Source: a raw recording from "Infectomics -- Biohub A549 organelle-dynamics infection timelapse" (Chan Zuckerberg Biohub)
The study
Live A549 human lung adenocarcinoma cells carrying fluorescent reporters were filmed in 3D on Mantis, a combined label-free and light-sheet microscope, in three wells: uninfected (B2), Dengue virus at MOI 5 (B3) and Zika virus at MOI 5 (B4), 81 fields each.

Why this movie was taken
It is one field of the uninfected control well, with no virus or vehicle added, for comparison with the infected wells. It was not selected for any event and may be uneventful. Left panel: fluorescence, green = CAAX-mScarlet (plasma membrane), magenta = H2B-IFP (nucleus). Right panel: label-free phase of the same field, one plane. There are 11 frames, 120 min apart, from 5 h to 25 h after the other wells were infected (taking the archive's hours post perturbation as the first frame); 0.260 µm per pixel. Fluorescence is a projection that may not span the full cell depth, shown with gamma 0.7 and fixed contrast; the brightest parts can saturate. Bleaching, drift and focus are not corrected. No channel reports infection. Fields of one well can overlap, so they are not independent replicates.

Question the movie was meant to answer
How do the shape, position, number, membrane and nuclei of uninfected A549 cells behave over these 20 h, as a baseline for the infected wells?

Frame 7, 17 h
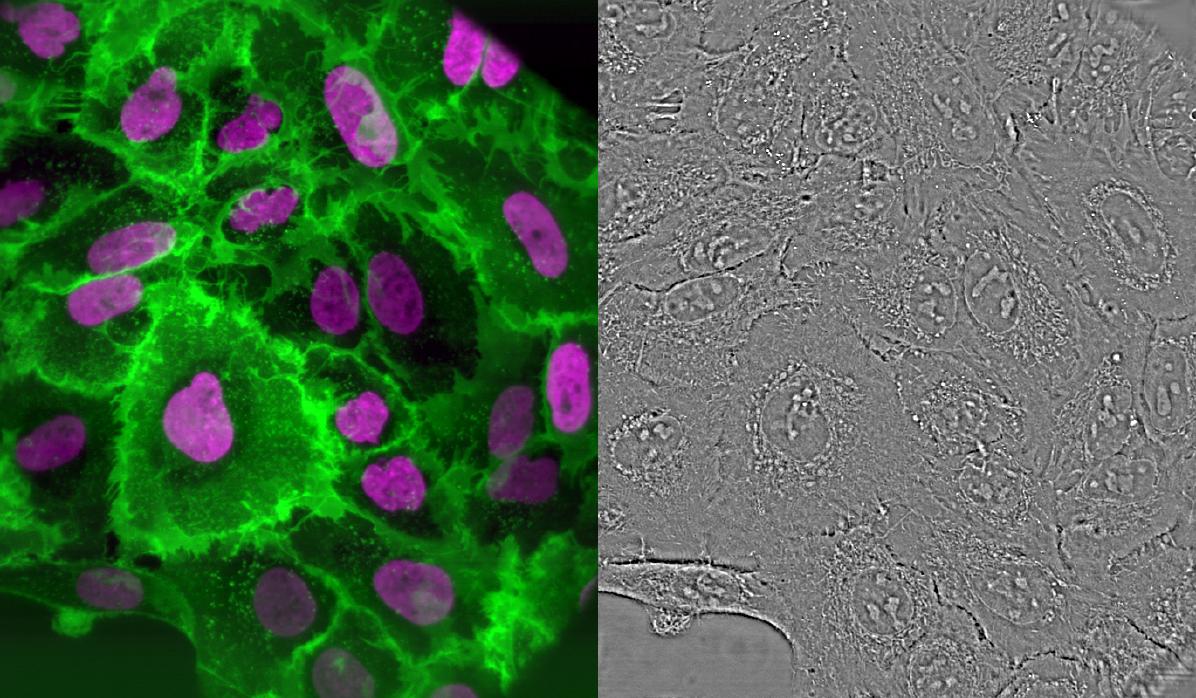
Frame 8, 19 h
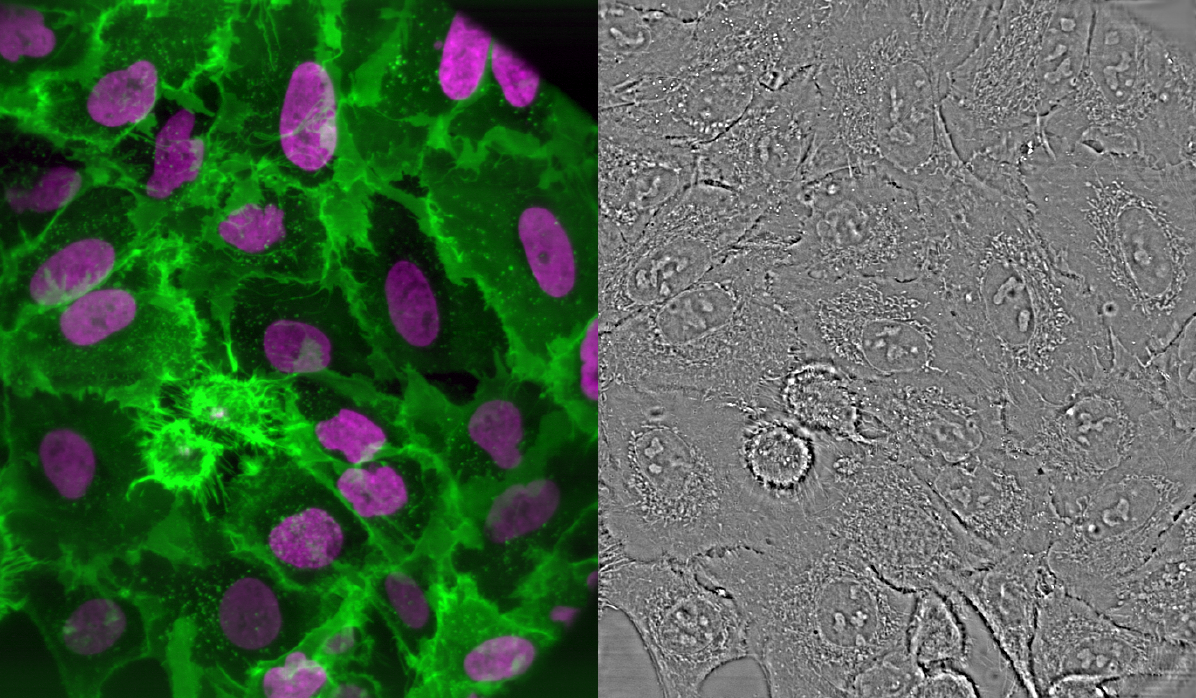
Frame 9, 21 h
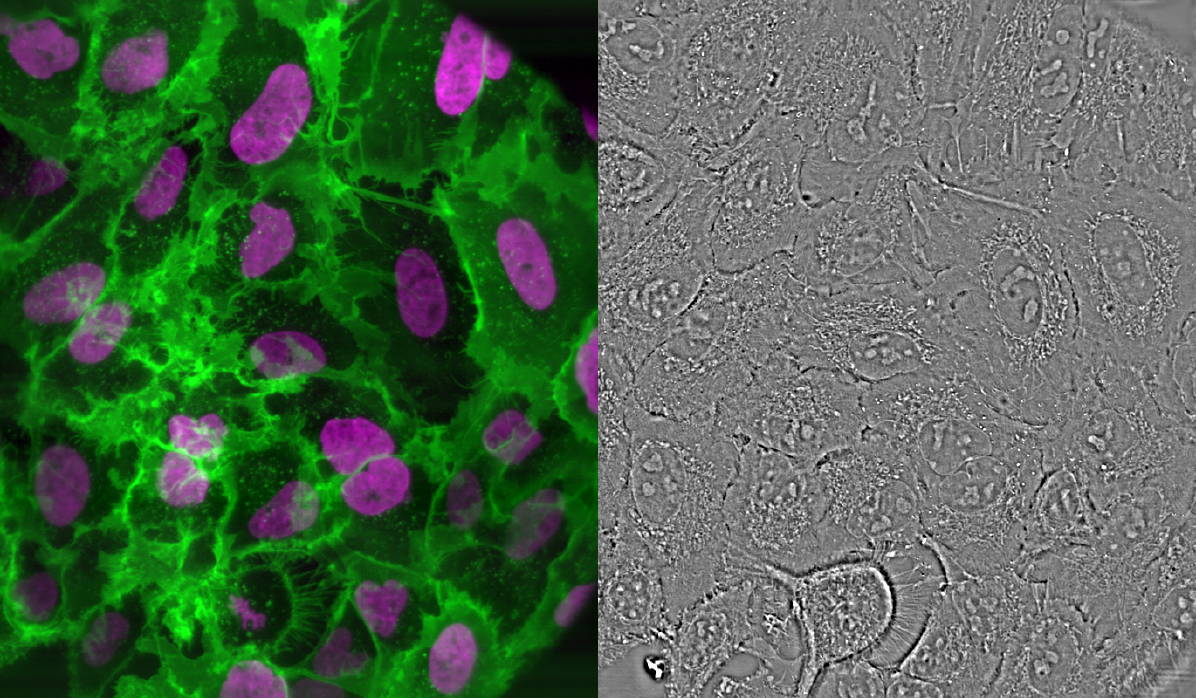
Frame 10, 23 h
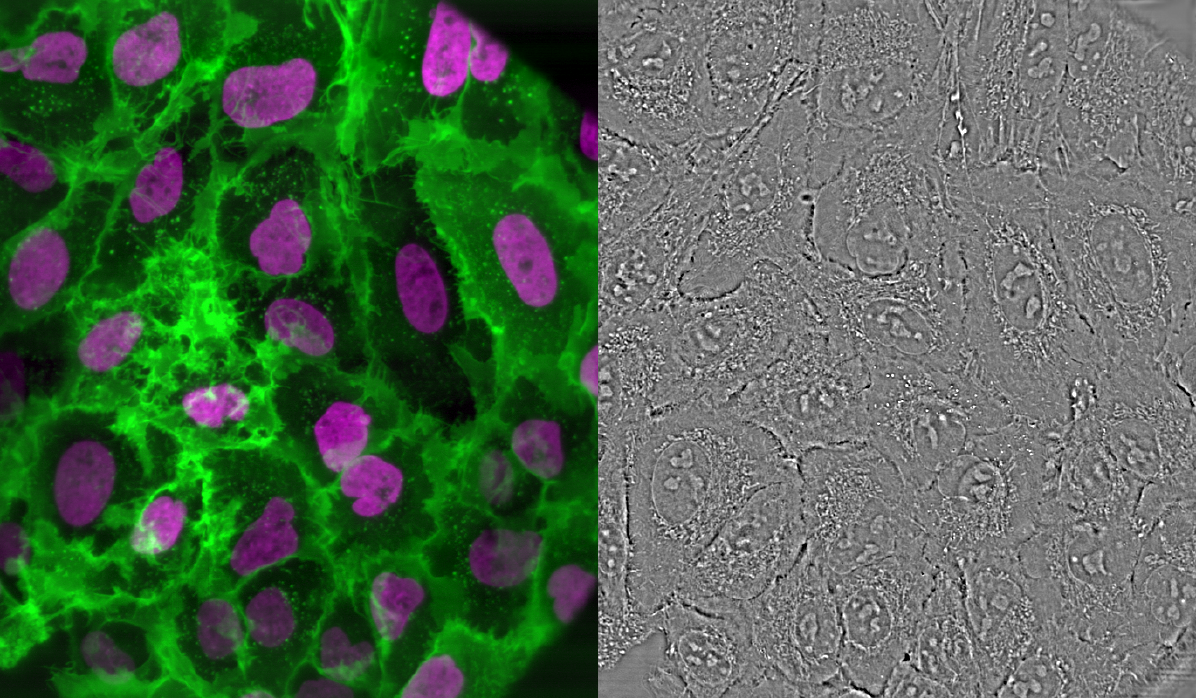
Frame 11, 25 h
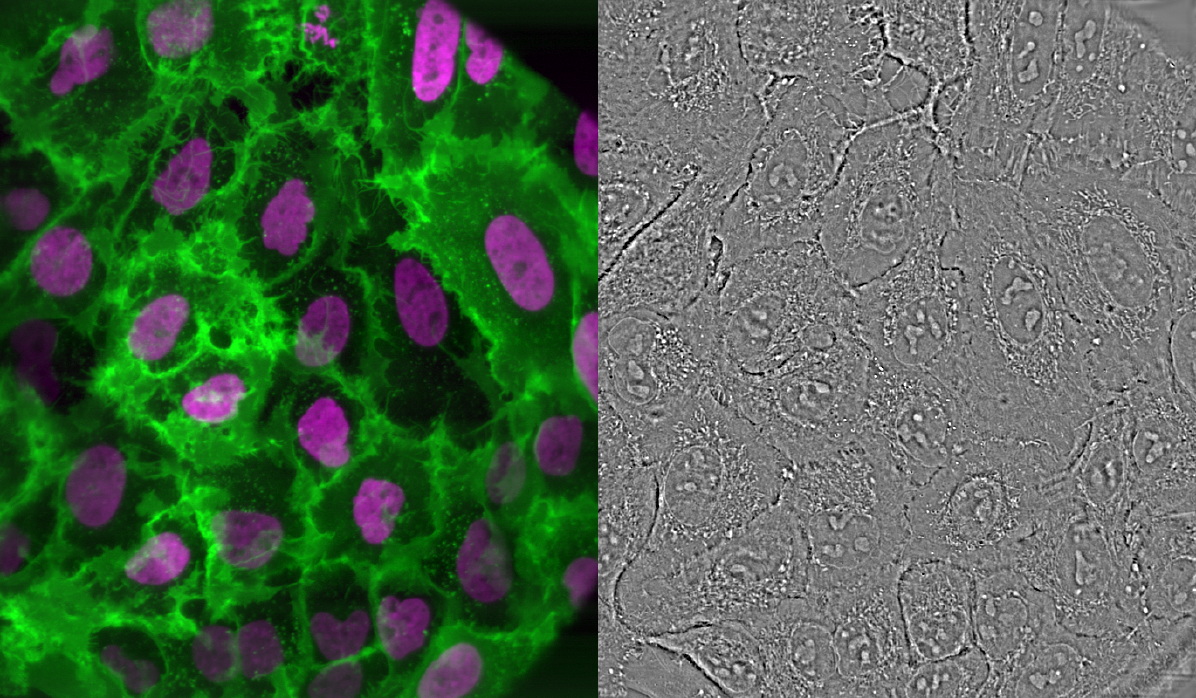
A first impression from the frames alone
Daughters of the spread cell stay in a lacy, ruffled membrane state for at least 4 h and may sit partly on top of neighbours. Seen: neighbours occupy the vacated footprint by 19 h. From 21 h to 25 h a honeycomb of folded CAAX-mScarlet covers the area beside the daughters, and at 25 h it forms a ruffled ring around a neighbouring nucleus as well. Other daughters here are flat within one interval. The likely daughters showed almost no H2B-IFP at 19 h, which fits nuclei above the imaged slab. Inference: having lost their ground while rounded, the daughters may keep surplus membrane and crawl over or between neighbours instead of respreading on the substrate. Alternatively the lace belongs to the neighbour it surrounds.

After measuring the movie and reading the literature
One divided cell's daughters with lacy membrane
After one large lung-cancer cell divided, its two daughters flattened within about two hours, yet lace-like membrane stayed visible around them, clearly for only one of the two by the last frame, and a cell with no division seen in another field showed lace just as strong.

No test here decides what the lace is. Height needs z-stacks, ownership needs more than one membrane colour, and cause needs many divisions; none was available or run. What follows concerns one division.

A very large, bright-membraned cell (about 3,820 µm²) divides between 17 and 21 h in an uninfected control. Its lineage is firm: the rounded pair at 19 h shows 4% of the mother's H2B, the touching nuclei at 21 h 79%, and the separate nuclei at 23-25 h 89%. The dip fits chromosomes lifted out of the imaged slab during rounding (inference) and is seen in one frame.

Lace-like membrane is present near both daughters at 21 and 23 h (percentiles 99/99 and 100/98 of 593 nucleus-frames) and at 25 h (99/93). Five variants of the score agree. By nearest nucleus, however, the lower daughter has under 3% of it at 25 h, so 4 h of persistence is clear for one of two. The only comparison pair scored throughout, first seen one frame earlier, started at 91/75 and fell to 31-68. Four other pairs, one frame each, ranged from 44 to 97.

The reading that the daughters sit on neighbours instead of respreading is not supported. By 21 h the rounded halo has gone, phase texture is within other cells' range though slightly above median, and nucleoli are in focus. These daughters therefore flatten within an interval too. CAAX over their nuclei is 0.22-0.38, against 0.10-0.12 for the comparison pair, but the neighbour's nucleus also reads 0.21-0.23.

Several measurements go against a special post-division state. A cell with no division seen in another field shows equal lace for 4 h (99-100). The mother's position already scored at about the 99th percentile at 11 h, though only 71 at 17 h; the score also responds to speckle and bright edges. The neighbour rises from 65 to 95-99, and 25-30% of the lace is nearest to it.

Projection could have produced much of the pattern: membranes of two cells at different heights add up in one image, and an upper surface entering a limited slab would look like new lace. Saturation, brightness scaling and frame shift do not explain it.

The nearest paper opened, PMC7614879, describes daughters respreading into the mother's footprint; PMC4807848 describes surplus surface stored in folds on rounding. What remains new is a single coincidence: a footprint judged by eye to be filled by neighbours, followed by about 4 h of lace. A link between the two is inference.

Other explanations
1. Lace unrelated to division: a general ruffled state of bright or crowded cells, or the upper surface coming into the imaged slab (about 30%). For: in other4 a cell with no division seen changes from a ring with dark centre to lace at 21-25 h (0.37, 0.31, 0.35); high scores at the mother's position at 9-11 h. Against: the one sister pair followed nearby fell to 31-68 by 4-8 h after first sight; whole-field lace has no consistent trend with nuclear count.

2. Lace mainly the neighbour's or another bright cell's (about 10%; could be higher, since ownership is untested). For: neighbour score 65 to 95-99; its nucleus sits inside the ring at 25 h. Against: the daughters' nearest-nucleus share is larger and folds project over their nuclei. Neither fact fixes ownership.

3. Daughters stay on top of neighbours instead of respreading (about 5%). For: H2B almost absent at 19 h; membrane patches over nuclei. Against: 79-89% of H2B back and nucleoli in focus from 21 h. Similar patches lie over many unrelated nuclei. Thin overlap at the cell edges is not excluded.

4. Saturation, brightness scaling or shift alone: under 3%. Projection and slab depth are NOT excluded and are part of rival 1.

5. Death or failed division: unlikely; two intact, separate nuclei hold 89% of the H2B.

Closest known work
Nearest: PMC7614879 (passages read). Daughters normally respread along retraction fibres into the mother's footprint; Ras-V12 cells leave it. Same: respreading judged against a footprint. Differs: MCF10A cells; no hours-long lace and no footprint taken by neighbours in the passages read.

PMC4807848 (passages read): rounding stores a several-fold excess of surface in folds and bleb-like protrusions, said to apply to mitosis. Differs: detached CHO cells and models.

PMC4696517 (passages read): MDCK cells escape confinement to divide and their daughters return. Differs: micropillars, no lace.

PMC12324399 (passages read): daughters reinsert basally with neighbour exchange. Differs: columnar organoid epithelium, no ruffling.

PMC8042924 (not opened; abstract only): Rac1-driven dorsal lamellar ruffles by lattice light-sheet; no division context in the abstract.

Left as new: only the single-event coincidence of a neighbour-filled footprint with lace for about 4 h.

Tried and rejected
- Daughters remaining above the slab: rejected after 19 h by H2B return and phase.
- Footprint vacancy by green threshold: uninformative.
- Lace as a marker of late or crowded fields: no consistent trend.
- Lace ownership by nearest nucleus: gives shares, not ownership.
- Lace score as specific to honeycomb membrane: not specific; it also marks speckle, retraction fibres and bright edges (a check picture, a check list).
- Daughter spread area: not measured.
- Not run: z-stacks (not available), census of all divisions, Dengue fields. The call budget was spent when this report was revised, so no new test was added.

